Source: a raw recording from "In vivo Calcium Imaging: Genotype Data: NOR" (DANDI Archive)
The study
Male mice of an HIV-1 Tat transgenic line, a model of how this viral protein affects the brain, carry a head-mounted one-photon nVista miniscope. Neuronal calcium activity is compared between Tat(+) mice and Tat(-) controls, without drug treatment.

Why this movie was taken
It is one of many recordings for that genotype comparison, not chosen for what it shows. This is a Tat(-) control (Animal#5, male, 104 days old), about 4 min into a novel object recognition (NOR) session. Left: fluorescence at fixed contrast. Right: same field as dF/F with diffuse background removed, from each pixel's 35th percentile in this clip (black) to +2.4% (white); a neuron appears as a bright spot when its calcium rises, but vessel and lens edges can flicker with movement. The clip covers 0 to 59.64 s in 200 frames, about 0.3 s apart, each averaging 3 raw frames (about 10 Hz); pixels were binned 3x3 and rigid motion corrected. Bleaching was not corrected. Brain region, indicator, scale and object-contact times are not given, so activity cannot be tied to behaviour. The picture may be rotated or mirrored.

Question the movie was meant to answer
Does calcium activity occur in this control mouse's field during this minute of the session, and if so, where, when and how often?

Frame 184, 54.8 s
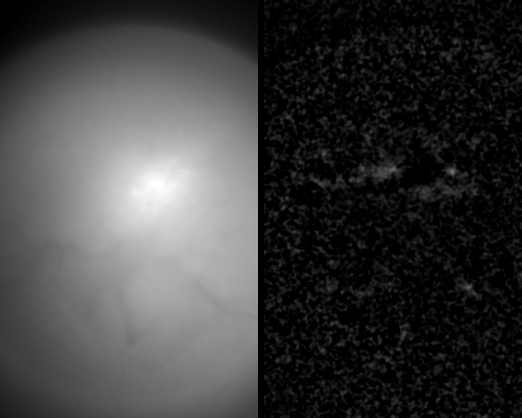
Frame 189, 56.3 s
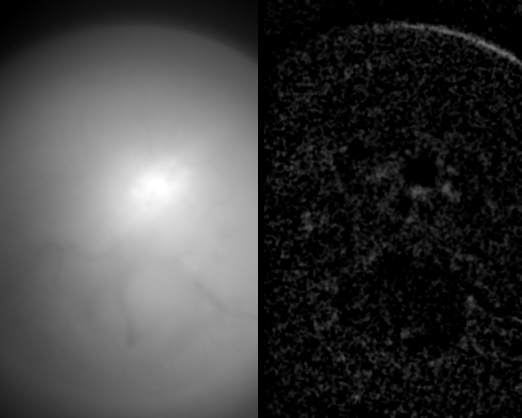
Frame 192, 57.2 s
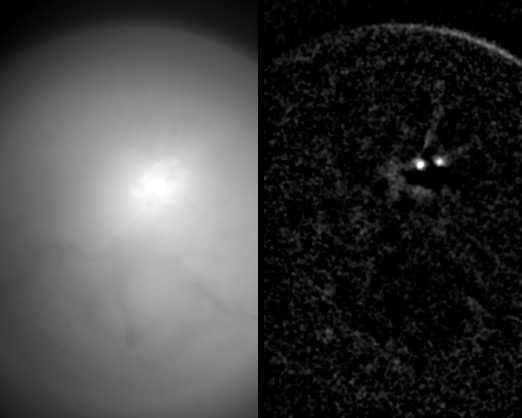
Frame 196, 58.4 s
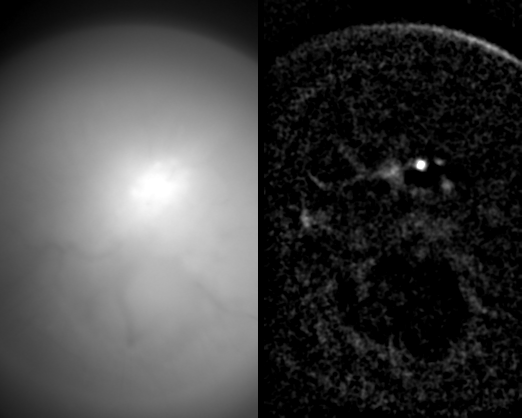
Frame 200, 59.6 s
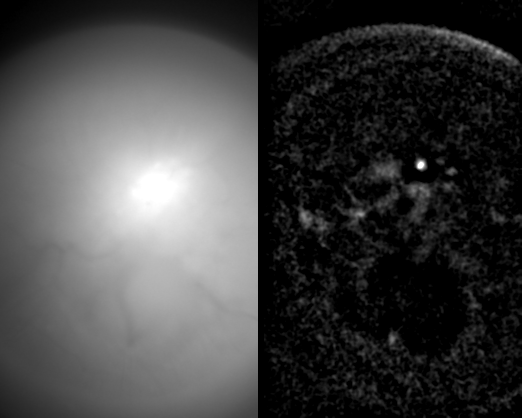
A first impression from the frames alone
A field-wide fluorescence rise at the end, still climbing when the clip stops. Frames: diffuse signal rises from about 54.5 s, steepens from 57.8 s and reaches about 6% averaged over the field (8% in the brightest tissue) by 59.6 s, larger than anything earlier. Several recurrently active cells fire during it. Inference: collective spiking and neuropil calcium (an arousal or movement state) is likely. A fall in absorbing blood volume, a slow focus change or an illumination change are alternatives; uneven gain across the field argues against simple illumination. The rise begins about 2 s before the lens rim brightens at 56.3 s, so if real it may precede the movement.

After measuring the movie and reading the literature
Whole-field brightening as the clip ends
In one of six one-minute clips, the tissue seen through a mouse's head-mounted microscope brightened by about 6% in the last five seconds; the timing and pattern rule out a lamp change or a movement as the whole cause and make shared nerve calcium likely, but blood flow was not tested.

The cause is untested: the recording has no calcium-free channel, lamp log, behaviour or later frames. What is seen is one event in one of six movies. Over the last five seconds the mean fluorescence of this control mouse's field rises 5.9%, and tissue left of the bright core rises 10%. Earlier in the clip no five-second rise exceeds 1.9%; the other five movies reach 1.3-2.7%. Smaller shared fluctuations occur in all of them, so only the size stands out.

It comes in steps: a bump at 53 s, a step at 54.5 s, a dip, then a steep rise from 57.8 s. By the end the lower field has levelled off while the upper still gains, ever more slowly. The clip cuts off before a peak or decay.

A brighter lamp would lift everything together. Yet at 54.5 s the upper tissue starts two frames before the lower, and a dark disc gains half as much light as equally bright tissue elsewhere. A lamp change is therefore not the whole cause. A common part is possible, since one gain fits 96% of the squared change, and this event is among the most gain-like of those measured. An order reversal that I first saw in the last rise was an effect of the cut: both regions start together, and the lag varies with the window.

The lens rim shifts half a pixel at 56.3 s, but the first step comes about 1.5 s earlier, and earlier rim shifts came with changes of at most 0.8%. Contrast does not fall, although blurry out-of-focus light could hide a small focal shift.

Blood is the hardest rival. Calcium-free GFP brightens about 1% when mice start to run. Visible vessels keep their contrast here, and a 2-5% loss would have shown in the same measure, but unseen vessels could contribute, and staggered timing fits blood as well as calcium.

I put calcium in neuropil and out-of-focus cells at about 60%. The final map resembles activity at 15-19.5 s (r=0.87) but matches other episodes less well (0.59 to -0.19) and follows resting brightness (0.60). Patches and fine lines appear, but new active cells are not shown: three peaks against zero to two.

Whole-field neuropil bursts in freely moving mice are already described (PMC6338468), and large backgrounds are standard in this method (PMC5871355). Nothing here goes beyond a further, large, incompletely recorded example. The next minutes of the raw recording are the first thing to check.

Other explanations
1. Less absorbing blood or changed oxygenation: about 20% as main cause, likely a contributor. For: calcium-free GFP brightens about 1% at locomotion onset (PMC12119086); regional lags and a static map fit blood as well as calcium. Against: visible vessels do not lose contrast (1.02 at the end; an injected 2% or 5% loss reads 1.006 or 0.987); local rise of 10%. Vessels above or outside focus are untested.
2. Lamp or gain change: about 5% as the whole; a common part is not excluded, capped by the least responsive zone (4.6% on F-374). For: 96% gain fit. Against: the two regions start and stop at different times.
3. Movement or focus: about 12%. For: the rim shifts at 56.3 s and stays shifted through the largest rise; field mean and rim displacement correlate at 0.48 over this clip. Against: the first step is earlier; earlier jumps gave <=0.8%; tissue contrast 1.00, where a test blur gave 0.93. A small axial shift of already blurry light could escape this test.
4. Projection, averaging or excerpting: about 3%. Three-frame averaging (0.3 s) cannot make a 5-s rise but makes lags one-frame estimates. The per-clip percentile baseline affects only the right panel; I measured the left, at fixed contrast. Saturation only reduces the rise. Excerpting does matter: the clip ends during the rise, so peak and decay are unknown and late half-rise times depend on the cut.
5. Seizure or spreading depolarisation: nothing positive supports it; decay and spread cannot be judged.

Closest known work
Nearest: PMC6338468 (opened by passages). Microendoscopy in freely moving mice: bursts of striatal cholinergic neuropil permeate the whole field and precede somatic signals. Same: field-wide diffuse brightening in a freely moving mouse. Different: known cell type and region, many events, slice validation; here one truncated event without a calcium control. Left as new: only the example itself, in this mouse.
PMC5871355 (opened by passages): large background fluctuations in one-photon endoscopy from out-of-focus cells, neuropil, blood and global drifts. Same signal class; treated as contamination.
PMC12119086 (opened by passages): calcium-free GFP rises about 1% at locomotion onset, linked to vessels. The main rival; smaller, head-fixed.
PMC11136495 (opened by passages): widespread, uneven cortical activity with walking and arousal; two-photon, behaviour measured.
PMC5519560 (abstract only): neuropil activity coherent over long distances in visual cortex.

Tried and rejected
- Reversed regional order between steps: withdrawn. The late lag runs from -0.07 to -0.44 s with window choice and onsets coincide.
- Regional lag as a mark of this event: rejected; lags of similar or larger size occur in the other movies.
- Simple illumination gain as the whole: rejected by unequal start and stop times and the disc's half response; not as a part.
- Defocus: no contrast loss, with shift and blur controls.
- Loss of visible vessel contrast: not seen, with an injected-loss control.
- Rim motion as driver of the first step: rejected.
- Newly active cells: 3 against 0-2, not used as support.
- Dark hole in core: display saturation. The lower dark disc, about 98 px wide, is a real less responsive zone of unknown nature.
- Two scripts stopped on errors; the missing parts were rerun.

